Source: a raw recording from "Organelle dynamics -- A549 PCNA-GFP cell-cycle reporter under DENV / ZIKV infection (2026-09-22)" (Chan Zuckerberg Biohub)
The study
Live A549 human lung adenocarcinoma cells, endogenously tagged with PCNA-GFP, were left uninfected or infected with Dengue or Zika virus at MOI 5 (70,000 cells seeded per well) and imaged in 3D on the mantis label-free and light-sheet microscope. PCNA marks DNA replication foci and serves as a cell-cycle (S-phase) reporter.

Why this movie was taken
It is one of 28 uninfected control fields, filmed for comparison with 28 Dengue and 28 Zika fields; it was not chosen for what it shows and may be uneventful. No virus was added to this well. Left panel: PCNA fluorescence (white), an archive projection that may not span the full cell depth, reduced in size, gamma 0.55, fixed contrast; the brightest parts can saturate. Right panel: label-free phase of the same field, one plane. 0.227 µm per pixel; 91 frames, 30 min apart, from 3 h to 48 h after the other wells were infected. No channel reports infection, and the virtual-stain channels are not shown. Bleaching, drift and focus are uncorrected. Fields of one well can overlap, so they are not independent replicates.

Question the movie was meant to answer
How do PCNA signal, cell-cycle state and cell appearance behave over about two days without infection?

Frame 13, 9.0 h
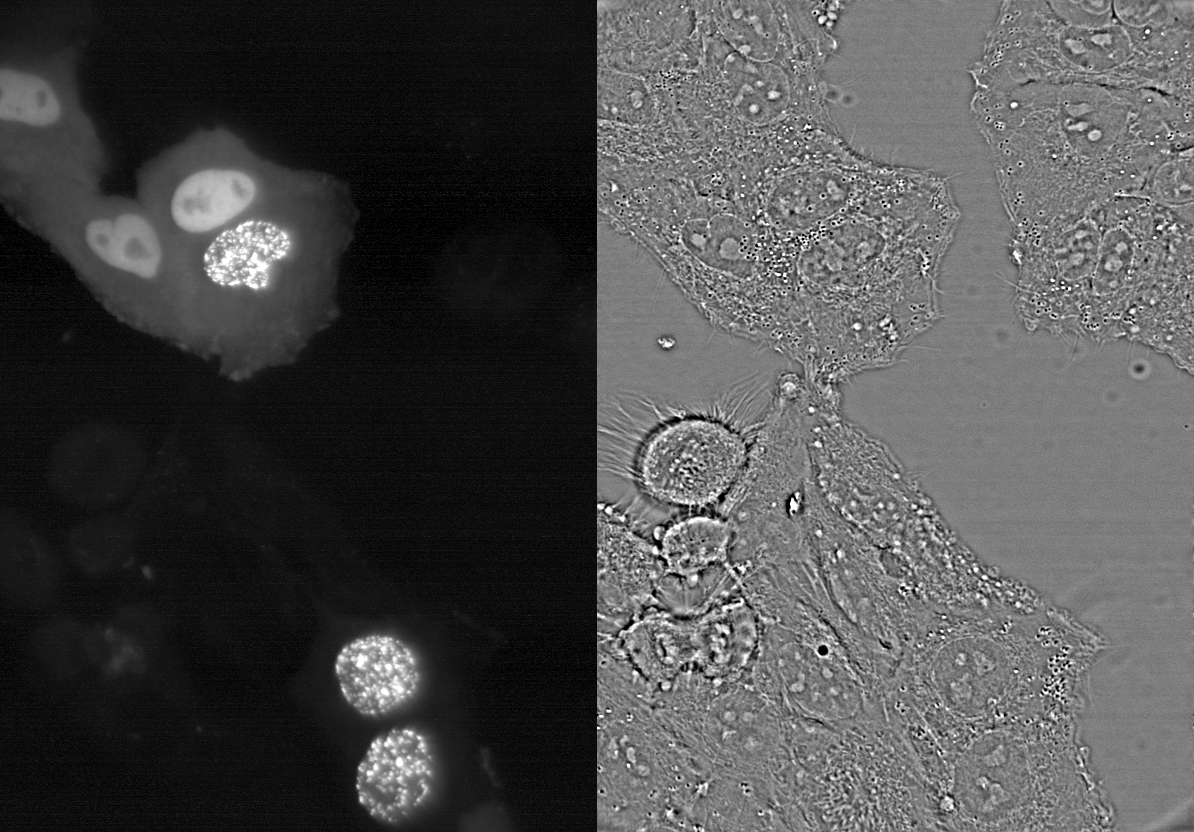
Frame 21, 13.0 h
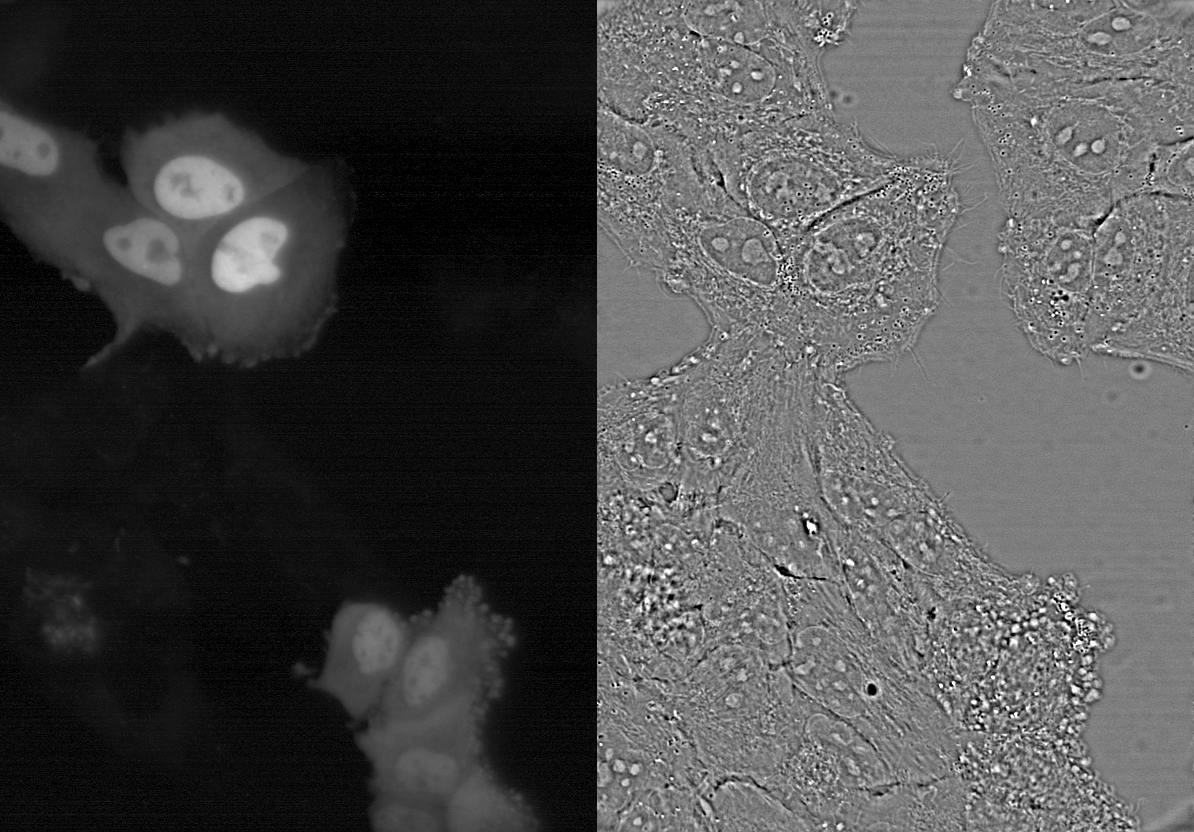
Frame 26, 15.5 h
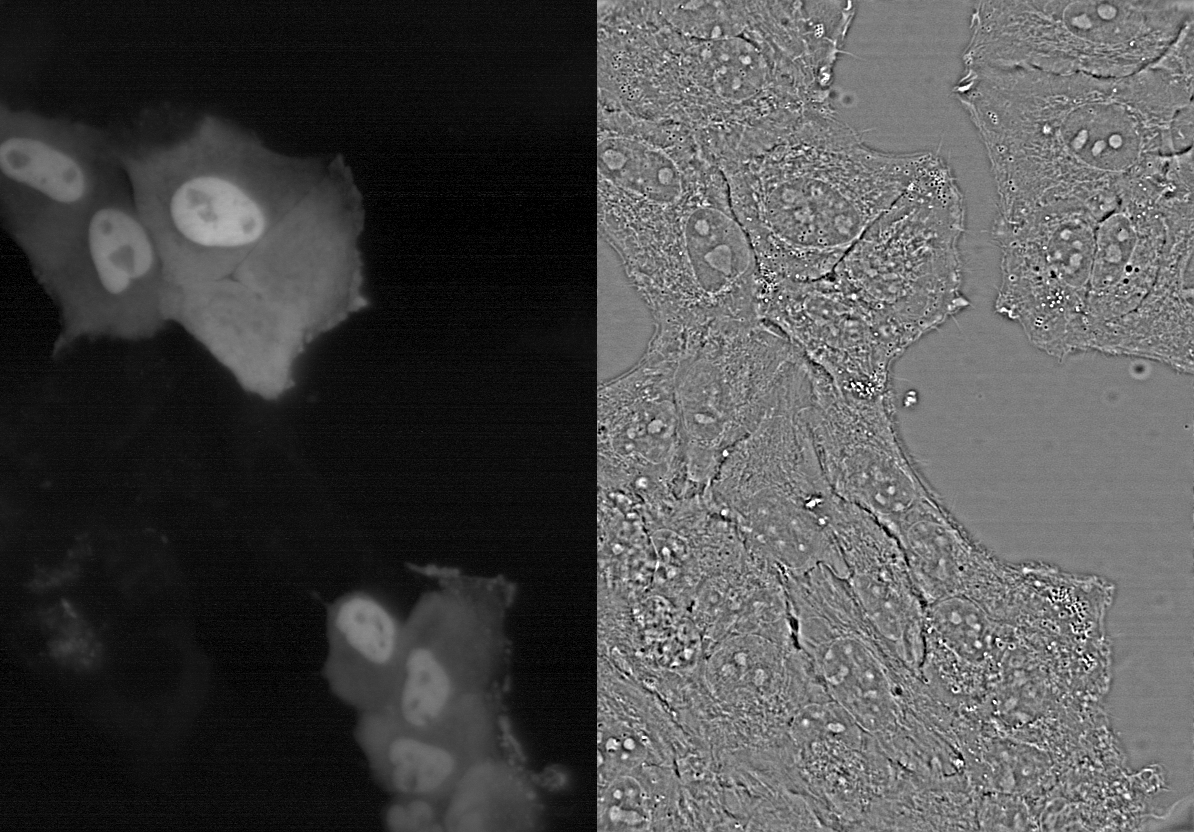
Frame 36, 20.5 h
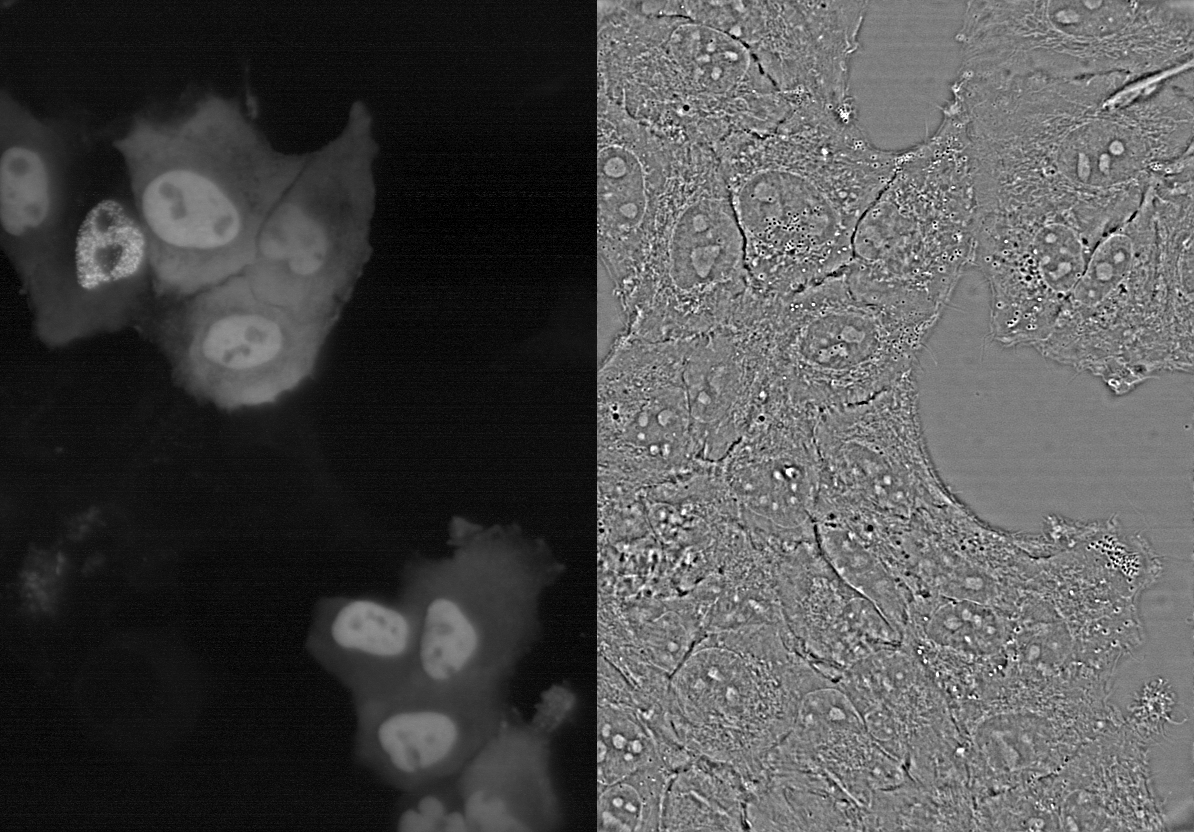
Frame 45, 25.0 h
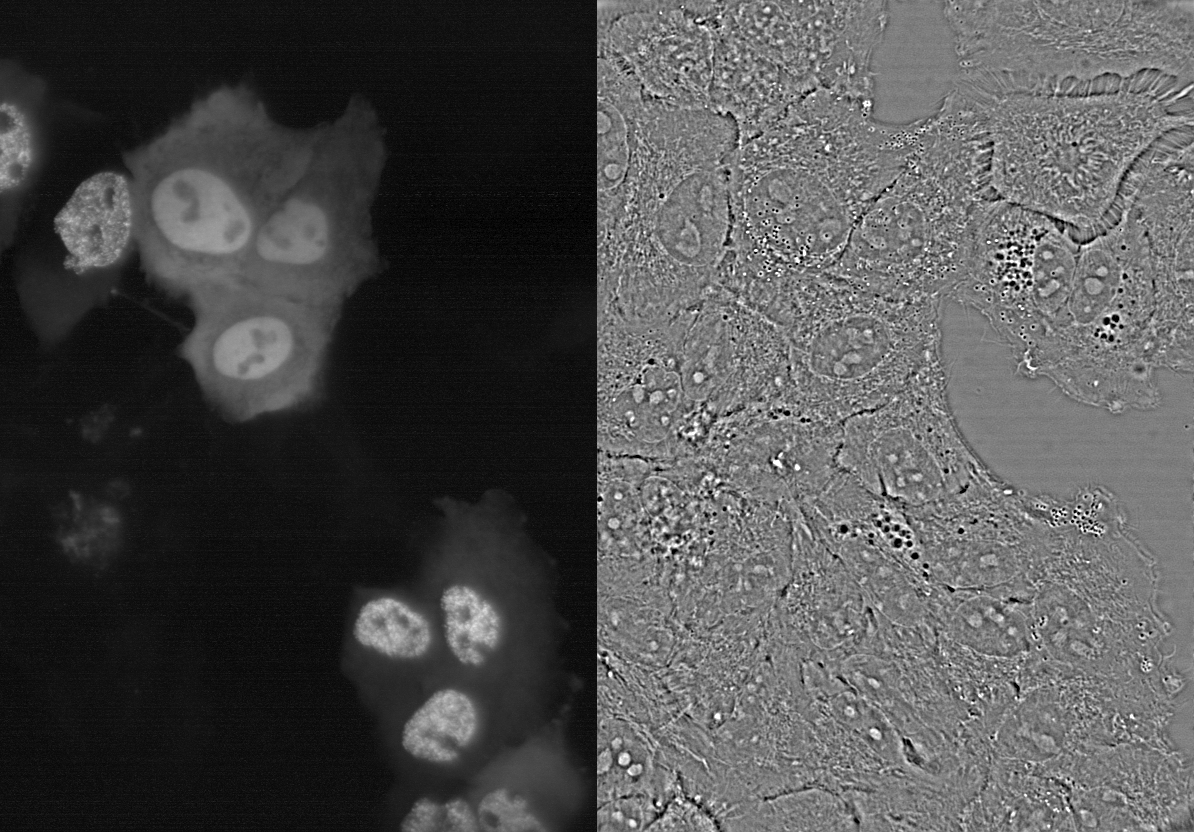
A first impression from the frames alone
A cell finishes replication, never divides for 43 h, and its PCNA drifts from a G2-like to a G1-like nucleus-to-cytoplasm balance. Seen: its foci dissolve by 4.5 h, no foci or rounding follow, and the nucleus enlarges. At first the nucleus is very bright against its cytoplasm, like the lower G2 nuclei at 10.5 h and 40 h. From about 22 h, and clearly by 28-48 h, it is dimmer and only modestly above a still-visible cytoplasm, resembling G1 daughters. Bleaching alone should not change this ratio much. Inference: the cell may have left G2 for a tetraploid G1-like or senescent state without mitosis, rather than waiting in G2. Cell flattening and projection could contribute to the change.

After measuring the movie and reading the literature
One untreated cell replicates but never divides
One untreated lung cancer cell finished copying its DNA at about 4.5 h but did not divide in the next 43 h, while six other cells timed divided within about 2-5.5 h; its nucleus nearly doubled in area and its replication protein became less concentrated there, but whether it left the cell cycle or only waited was not tested.

What decides between leaving the cycle and waiting in G2, namely DNA content, cyclins, p21 and the 3D stack, cannot be measured here. What follows is one cell's history.

At 3 h two abutting A549 nuclei are in S phase. The upper one has coarse late-replication foci for three frames, then is uniform at 4.5 h. A spot measure drops from 0.39 to 0.065 and never exceeds 0.078 in the remaining 43.5 h; the same measure rises more than three-fold when a neighbour's daughter enters S phase. The nucleus is tracked to the end without division, and none shows in the frames viewed. Six of six other cells timed, three here and three in two other control fields, rounded up about 2-5.5 h after losing their foci. The missing division is secure.

The nucleus spread from 194 to 351 µm². Nuclear-to-cytoplasmic PCNA fell about two-fold by 22-24 h, from 5.9 to 2.5 (4.6 to 1.8 against brighter cytoplasm), then levelled off or rose slightly. That end value matches the abutting neighbour's G1 daughter, about 2.4, against 4.6 for the neighbour in G2.

Several measurements limit this. Across cells G1 ratios span 2.35-6.6 and G2 ratios 4.6-14, so a ratio does not give the phase. Part of the early fall is rising cytoplasm. Left/right cytoplasm alone gives a fall to about 2.8 and a partial return to about 4. During the neighbour's G2 this cell changed little. Total nuclear PCNA is flat to 26 h if overlying cytoplasm is left in, but falls about 35% if it is subtracted. Projection, flattening and light-sheet shadows could therefore have produced part of the ratio change, though not the missing mitosis.

Withdrawal after S phase without mitosis is the best explanation, at about 55%; a stable long G2 arrest with spreading is the main rival, at about 35%. Tetraploidy is inferred from the replication pattern, and the trigger is unknown.

No repeat was found in four other control fields, sampled rather than tracked. The record reports nothing. The nearest paper opened follows PCNA and p21 in RPE-1 cells and finds G2 arrest after replication stress, rarely without it; another shows damaged G2 cells collapsing to a tetraploid G1 arrest, and slow PCNA loss is known to mark cycle exit. What is left as new is a single untreated A549 example and its ratio curve. The next step is a count over all 28 control fields with phase markers.

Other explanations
1. Stable, long G2 arrest with nuclear spreading (about 35%). For: the uncorrected nuclear total is flat to about 26 h while area grows; PCNA is long-lived and does not report cyclin B. Against: cytoplasm did not dim in parallel over the first 20 h; cytoplasm-subtracted content falls about 35%. Not excluded.

2. Projection, shadow or cytoplasm placement as the sole cause of the ratio change (about 10%). For: shadow bands, cytoplasm lying over the nucleus, partial recovery with left/right cytoplasm. Against: a fall to about 22-24 h appears with all three cytoplasm choices. It could not produce the missing mitosis.

3. Missed mitosis or identity swap (<2%). Against: continuous 30-min track; a mitosis would empty the nucleus of PCNA and leave two nuclei, as in neighbours.

4. S phase not finished (<3%). Against: coarse late-S foci, then a uniform nucleus for 43 h.

5. Light or culture stress as trigger: compatible with the best explanation or rival 1; cannot tell.

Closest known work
NEAREST: PMC5364389 (opened, passages): RPE-1 with mRuby-PCNA and p21-GFP; after aphidicolin 8 of 32 cells arrest in G2 with high p21, "rarely observed in unperturbed cells"; arrested cells later lose CDK2 activity. Same: a PCNA-followed cell that stops after S phase. Differs: cell line, drug, direct p21 and CDK2 readouts; no nuclear/cytoplasmic PCNA ratio in the passages read. Left as new: one untreated A549 example with its ratio curve.

PMC12316910 (opened): RPE-1 FUCCI; strong G2 damage gives p53/p21-dependent collapse to tetraploid G1 arrest without mitosis, up to 48 h; undamaged G2 6.0 ± 3.1 h. Differs: induced damage, phase reporters, ploidy measured.

PMC5464964 (opened): gradual loss of endogenous PCNA over 48 h marks exit after starvation; no loss in contact-inhibited HeLa. Differs: not exit from G2.

PMC11311332 (opened): PCNA mean plateaus in normal HeLa G2 (about 2.6 h). The nucleus here fell only about 5% from 4.5-6 h to 6-9 h, so the early part does not contradict it.

Not opened, abstracts only: PMC5418196, PMC4979019, PMC7619399, PMC12871375.

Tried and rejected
A gradient tracker and a watershed tracker lost the nucleus where it touched a neighbour; replaced by ellipse fitting. Some control masks failed (two frame-75 cells, daughter at frames 46 and 54) and were not used. Two apparent repeats in other control fields divided. The claim that nuclear PCNA was conserved was weakened because it depends on leaving overlying cytoplasm in. The claim that this cell fell while its neighbour's G2 ratio held steady was withdrawn: in that window the change is within method differences. The 48 h ratio was rejected as a shadow artefact. A regional sum around the neighbour's mitosis dipped about 15% and recovered, which hints at but does not prove a sum- or mean-like projection. The plotting step of a check failed after its numbers printed.

